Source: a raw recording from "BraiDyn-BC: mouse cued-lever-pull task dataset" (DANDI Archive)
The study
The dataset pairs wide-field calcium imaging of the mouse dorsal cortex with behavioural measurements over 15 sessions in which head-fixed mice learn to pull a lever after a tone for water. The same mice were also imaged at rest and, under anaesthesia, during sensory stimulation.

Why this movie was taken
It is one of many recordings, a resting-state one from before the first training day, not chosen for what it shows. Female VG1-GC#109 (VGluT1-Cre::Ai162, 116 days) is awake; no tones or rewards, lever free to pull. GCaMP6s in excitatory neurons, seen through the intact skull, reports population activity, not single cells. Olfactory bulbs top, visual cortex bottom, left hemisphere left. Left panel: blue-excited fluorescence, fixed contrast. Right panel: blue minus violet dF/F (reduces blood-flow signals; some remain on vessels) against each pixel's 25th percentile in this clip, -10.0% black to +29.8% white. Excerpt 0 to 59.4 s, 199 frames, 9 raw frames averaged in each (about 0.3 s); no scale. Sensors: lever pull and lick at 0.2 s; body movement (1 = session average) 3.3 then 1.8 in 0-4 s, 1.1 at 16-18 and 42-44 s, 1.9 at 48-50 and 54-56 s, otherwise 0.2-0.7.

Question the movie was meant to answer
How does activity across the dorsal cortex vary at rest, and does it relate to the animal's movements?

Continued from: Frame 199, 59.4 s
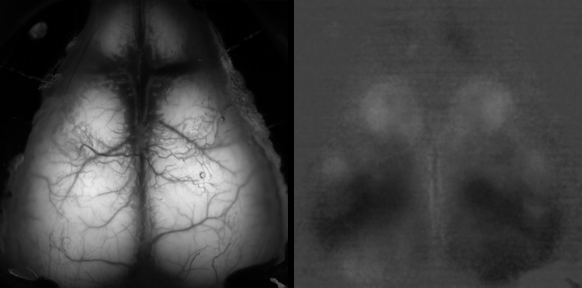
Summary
VGluT1 excitatory neurons in the dorsal cortex fire as bilateral networks, probably coupled by callosal, thalamic and arousal inputs; GCaMP6s blurs their activity over up to about a second. Over this minute the cortex never settled. It moved among three broad patterns.

In the movement layout, probable limb and trunk somatosensory cortex, the oblique band behind barrel cortex and often visual cortex were active (0.0, 1.5, 15.6, 42.9-43.2, 48.9, 53.4 s). In the whisker-type pattern, medial frontal and probable barrel cortices surged together, often in clusters (8.7, 10.8, 13.8, 22.8, 24.3, 26.4, 28.8-31.5, 33.9, 36.9, 40.5, 57.3 s). Troughs followed movement (3.3, 44.1, 50.1, 55.5 s) or came without much (5.7, 21.9, 51.6 s).

Smaller events were sometimes one-sided, such as the left parietal focus at 19.8-20.4 s. Switches often took under a second. Dips in the violet reference light, visible on material outside the brain, add up to about 6% everywhere (mainly 19-27, 36-39, 47-49 s). Area names are inferred from position.

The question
The movie answers partly. It shows clearly that resting activity varies widely, with areas rising and falling separately: 13.8 and 43.2 s are nearly opposite patterns.

The closest companion of movement is the olfactory bulb signal (rank correlation with the 2 s movement bins 0.80). The parietal layout appears in or close to all five movement episodes, the first including a lever pull and lick, but its bin average follows movement only weakly here (0.29), because parietal cortex also activates with low recorded movement (20.4, 52.2 s). Medial frontal activity is lower when the animal moves (-0.55), and whisker-type surges recur without gross movement. In a later resting clip of the same mouse, which moved more, bulbs and parietal cortex both followed movement closely (0.92, 0.89); in another mouse less so (0.52, 0.58). The medial frontal relation was not repeated. The parietal peak at 53.4 s precedes the 54-56 s bin, but 2 s averages cannot establish order. Without whisker, face or pupil records, cause remains open.

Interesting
1. The olfactory bulbs brighten with every movement episode, stay bright after the first until about 5 s, and stay low during most whisker-type surges. Sniffing may accompany body movement. The link is convincing, its cause is not: they also flared at 7.2 s with movement at 0.6. Record nasal airflow, or block a nostril.

2. Medial frontal and barrel cortices surge together almost in step, with the stronger side changing (right at 22.8 s, left at 28.5 and 39.3 s). This could be whisking, which in other mice drives barrel cortex through thalamus and secondary somatosensory cortex rather than motor cortex (PMC10860602), or internal activity, which is also prominent at rest (PMC10592480). Film the whiskers, then trim them or silence the thalamic input.

3. Troughs have mixed origins. At 44.1 and 51.6 s uncorrected fluorescence itself falls, suggesting synchronised pauses in firing; at 3.3 and 55.5 s about half, and at 50.1 s most, comes from the blood-flow channel. Confidence is moderate, since violet-excited GCaMP may carry some calcium signal. Record spikes simultaneously, and image GFP-only mice.

4. Midline streaks at 0.3-1.8, 48.6 and 52.8 s brighten in both channels, so they are not firing alone. The veins draining to the sagittal sinus probably lose blood around movement, as in running mice (PMC11931294). Image vein diameter and brain position together.

